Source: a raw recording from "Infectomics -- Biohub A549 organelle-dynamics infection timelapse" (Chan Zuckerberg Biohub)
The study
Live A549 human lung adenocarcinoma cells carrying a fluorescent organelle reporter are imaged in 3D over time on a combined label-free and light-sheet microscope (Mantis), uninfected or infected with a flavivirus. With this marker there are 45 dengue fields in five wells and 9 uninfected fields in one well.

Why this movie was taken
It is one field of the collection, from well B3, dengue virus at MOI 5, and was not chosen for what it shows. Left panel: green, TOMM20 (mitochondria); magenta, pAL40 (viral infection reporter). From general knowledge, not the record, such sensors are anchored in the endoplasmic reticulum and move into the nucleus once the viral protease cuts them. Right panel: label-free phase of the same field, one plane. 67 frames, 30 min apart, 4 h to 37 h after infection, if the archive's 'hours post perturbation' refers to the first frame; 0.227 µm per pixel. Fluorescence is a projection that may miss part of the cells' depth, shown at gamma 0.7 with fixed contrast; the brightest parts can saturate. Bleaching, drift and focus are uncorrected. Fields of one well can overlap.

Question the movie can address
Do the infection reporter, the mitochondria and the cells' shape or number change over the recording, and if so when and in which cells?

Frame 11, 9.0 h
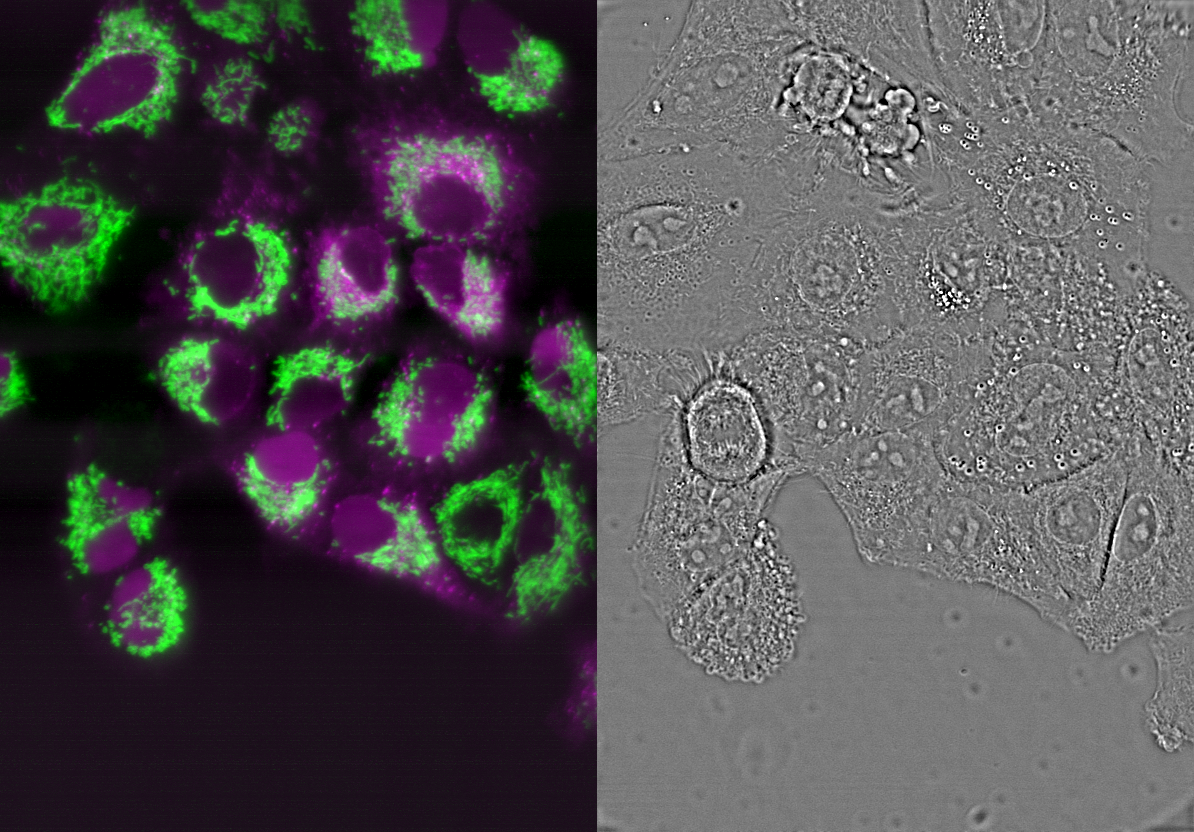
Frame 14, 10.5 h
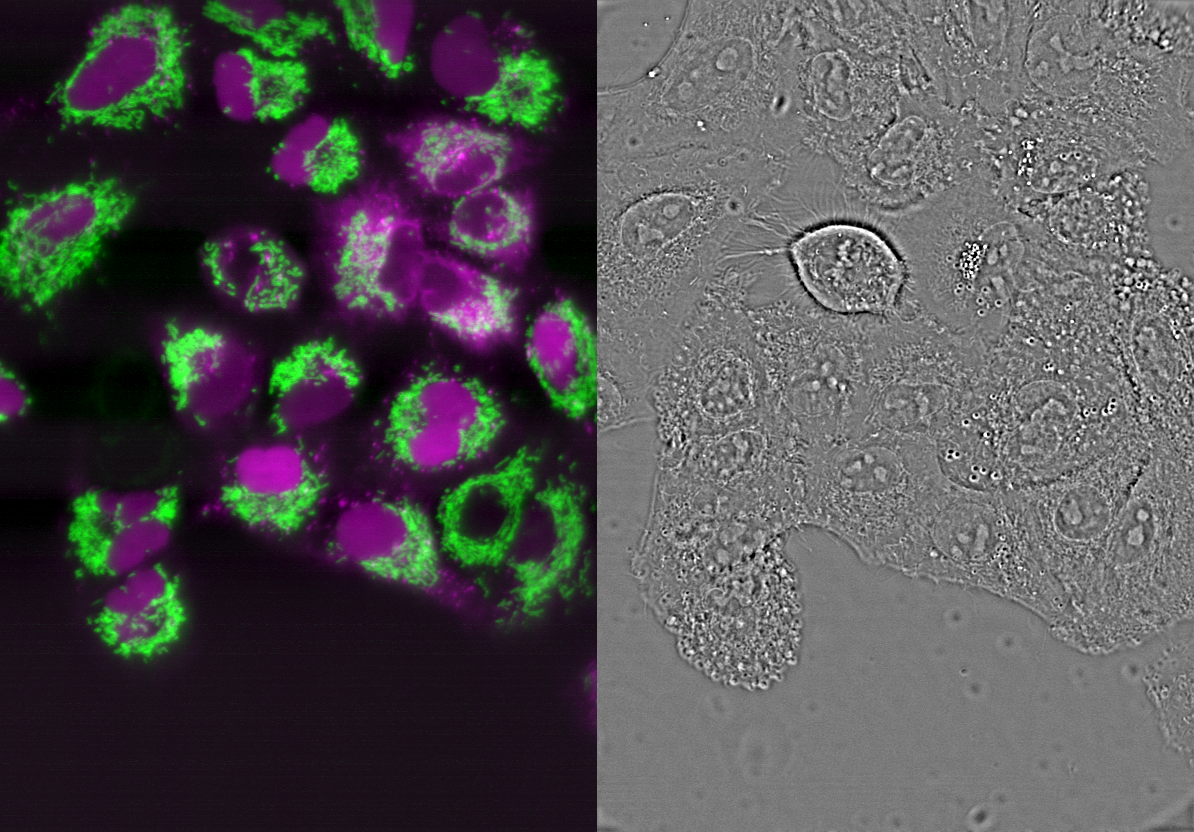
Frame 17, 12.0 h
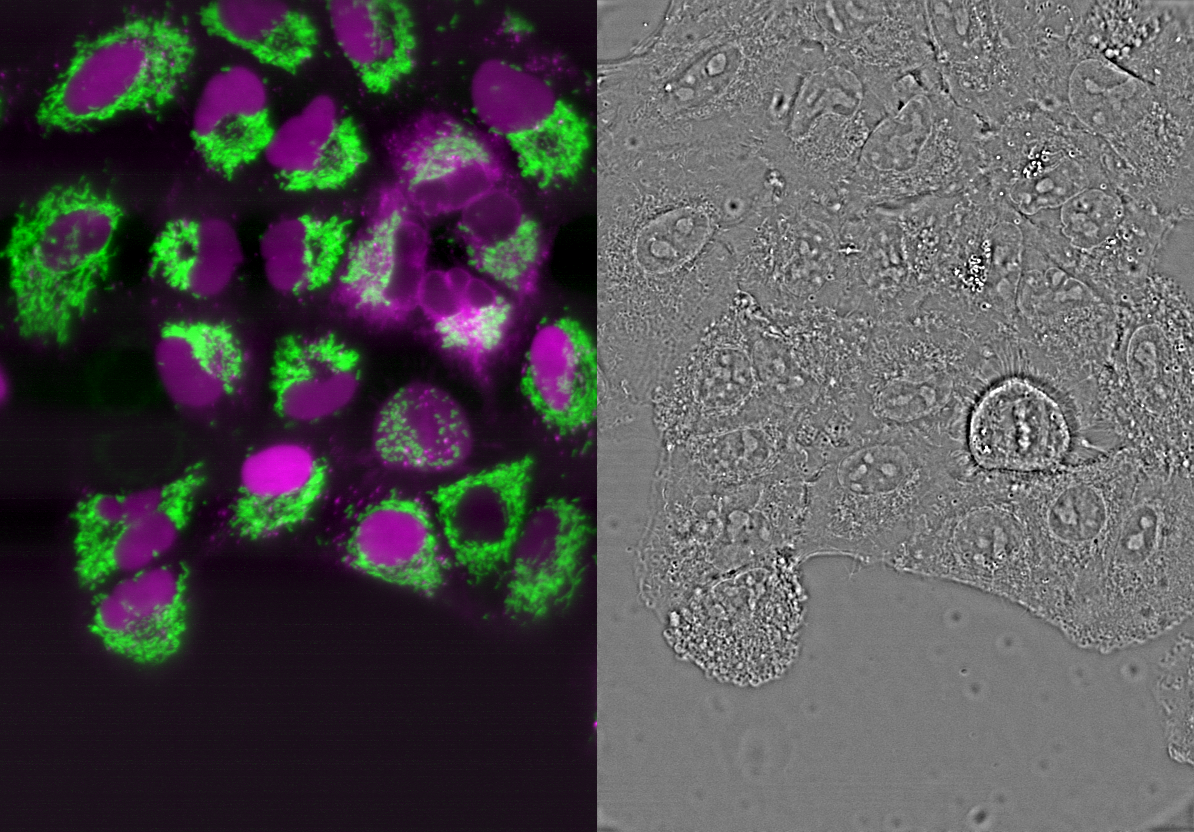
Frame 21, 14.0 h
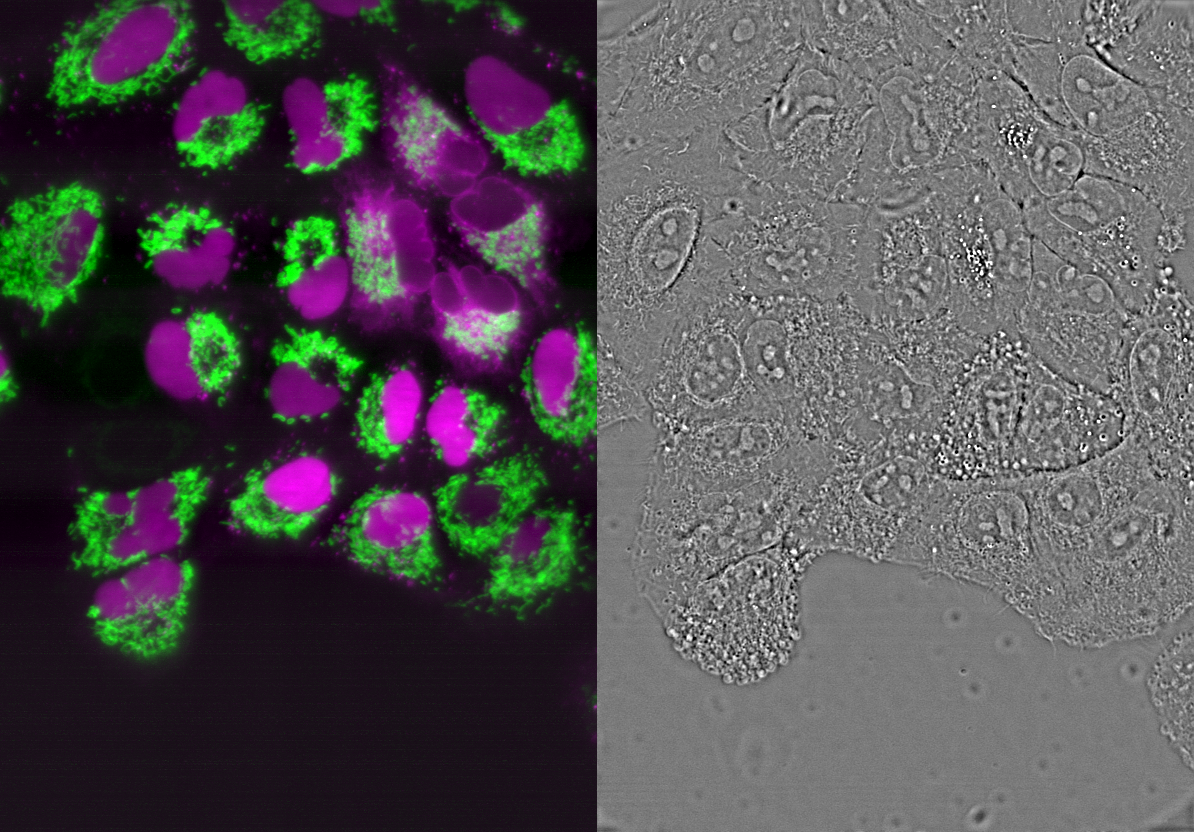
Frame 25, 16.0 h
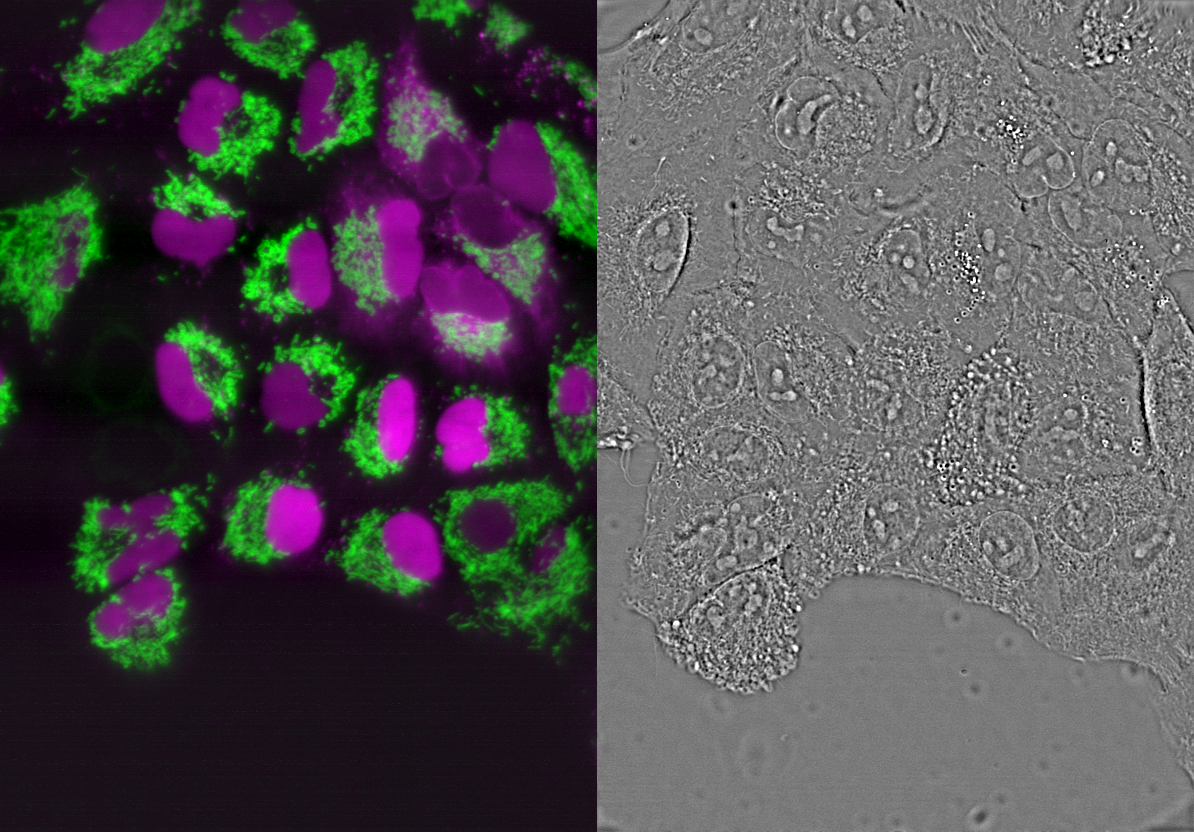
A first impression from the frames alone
Sensor cleavage follows lineage: one sister pair cleaves, the other sister pair does not. Frames: tracking back, the leftmost and lower strong expressers, which cleave at about 14-18 h, appear to be sisters from the droplet cell's division at 7.5-8 h. The two that stay rimmed and dim appear to be sisters from the neighbouring strong expresser's division at 10-10.5 h. All four touch and have similar sensor levels, so expression or location does not readily explain the split. When the lower uncut cell divides at 35.5-36 h, both of its daughters are also dim. Inference: the deciding state (virus entry, a replication-competent focus or a restrictive state) was probably set in the mother or inherited through mitosis, so what looked like random single-cell timing may be family-level. The two cleaving sisters differ in onset by only an hour or two. Two families alone could match by chance.

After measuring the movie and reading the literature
Sister cells usually share dengue sensor outcome
In three dengue wells, 10 of 11 traced pairs of sister cells shared the same sensor behaviour (both cut or both uncut), while one pair differed in timing by about 8 hours; whether sisters match better than unrelated neighbours, and why, was not tested.

The first reader's observation is right; the wider reading is only partly supported. The decisive comparison, sisters against unrelated or expression-matched neighbours, was not run, and no second marker says which uncut cells were infected.

In the main field two touching cells with strong sensor divide, at 7.5-8 h and 10-10.5 h. Both daughters of the first cut the sensor, crossing a nucleus-to-cytoplasm ratio of 1 at about 15 and 16 h, though one then fills several hours more slowly. Both daughters of the second keep a dark, rimmed nucleus for the remaining 26 h. These cells share frames, so focus, bleaching and display scaling cannot make the split. Projection overlap makes some ratios noisy, including brief values above 1 in the uncut cells.

Across three wells I traced 11 pairs: six uncut/uncut, four cut/cut and one discordant in timing. Several are weak. One cut/cut mother was already partly filled, one late-filling B4 sister leaves the field, one uncut pair was followed only 8.5 h, and four judgements were by eye. A partly cut pair in A4 is concordant but uncounted; B2 could not be tested; the control opened shows no filling.

The exception matters. An A3 cell divides at 5.5-6 h. One daughter fills from 12.5 h, the other only from about 20-21.5 h, and weakly. This meets, in timing, the refutation set for a deterministic rule, although both sisters finally fill. Shuffling outcomes within fields gives P=0.018 for all pairs, 0.067 without two weak pairs, and about 0.2 without a third (hand arithmetic). Pairs were found mainly by tracing back uncut cells, and A3's uncut families cluster.

The cause is inferred. Virus was added before every division seen, so daughters of an infected cell inherit virus and daughters of an uninfected cell inherit none; that ordinary explanation predicts concordance. A heritable restrictive state is possible, but a clone with a faulty sensor would look the same. Late filling in B4 and in the exceptional A3 pair shows that some delays are not a dead sensor.

No paper accompanies the record. The nearest paper opened times single cells with a similar dengue reporter, without lineage in the passages read. Similar sister fates under drugs are reported in abstracts. What remains new is a small sister-pair count. Tracking sisters, neighbours and expression-matched cells blind across all 45 fields, with endpoint staining of uncut families for viral protein or RNA, would decide it.

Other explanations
1. Chance: P from 0.018 to about 0.2 depending on which weak pairs are kept (a check and hand arithmetic); the main field's three pairs alone give 1 in 5. About 0.25.
2. Clonally inherited faulty sensor: fits uncut families side by side that never convert (A3). Against it as the sole cause: B4 E fills late, A4 pair is partly cut, A3 X lower sister fills late. Not excluded for any of the six uncut pairs. About 0.3.
3. Local protection, for example interferon: A3 uncut cells cluster, but cut cells touch and interleave with them. About 0.15 as main cause.
4. Sensor level: main uncut cells are strong expressers, A3 B cells weak; no expression-matched test was run. Below 0.1.
5. Mistracking or projection overlap: below 0.05 for the main lineages, about 0.1 for A3 X, whose lower sister is small and squeezed between neighbours.
Chance and the causes can act together, so these do not sum to one.

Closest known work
PMC9640912 (opened, passages only): FlavER reporter, DENV in U2OS, nuclear translocation timed per cell (12 mock, 23 infected). Same sensor principle and single-cell timing; different cell line, and no lineage in the passages read. Left as new: a small sister-pair comparison of sensor outcome.
PMC5850402 (not opened): live Zika infection imaging system; different virus; lineage unknown.
PMC5676043 (opening only): HSV-1 time-lapse; cell-cycle-linked host protein levels at infection correlate with starting viral gene expression. Same idea of prior cell state; no sisters in the opening.
PMC6299096 and PMC6303304 (openings only): sister correlations under chemotherapy; the first says sister fates were similar and not due to proximity. Same kind of phenomenon, no virus.
PMC6039982 (opening only): A549 pedigree correlations under a toxin; same cell line, no virus.
The searches found no sister-pair analysis of dengue onset; they cover only an open subset.

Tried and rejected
Main-field lower-right pair: already two cells at frame 1, kinship unknown; one fills weakly, one stays dim, so if they were sisters they would count against the claim. A4 late neighbours: also separate at frame 1 with different outcomes, kinship unknown. A3 non-cutting cell beside X: already separate at frame 1. Main divisions at 8.5-9 h and 10.5 h excluded because the mothers were already filling. Ring-based ratios in crowded areas are contaminated by neighbours. Not all divisions of cutting cells were catalogued, edge cells were not traced, and scoring was not blind. My first version misstated follow-up times for A3 B and B4 F and understated L/R rate differences; corrected here.

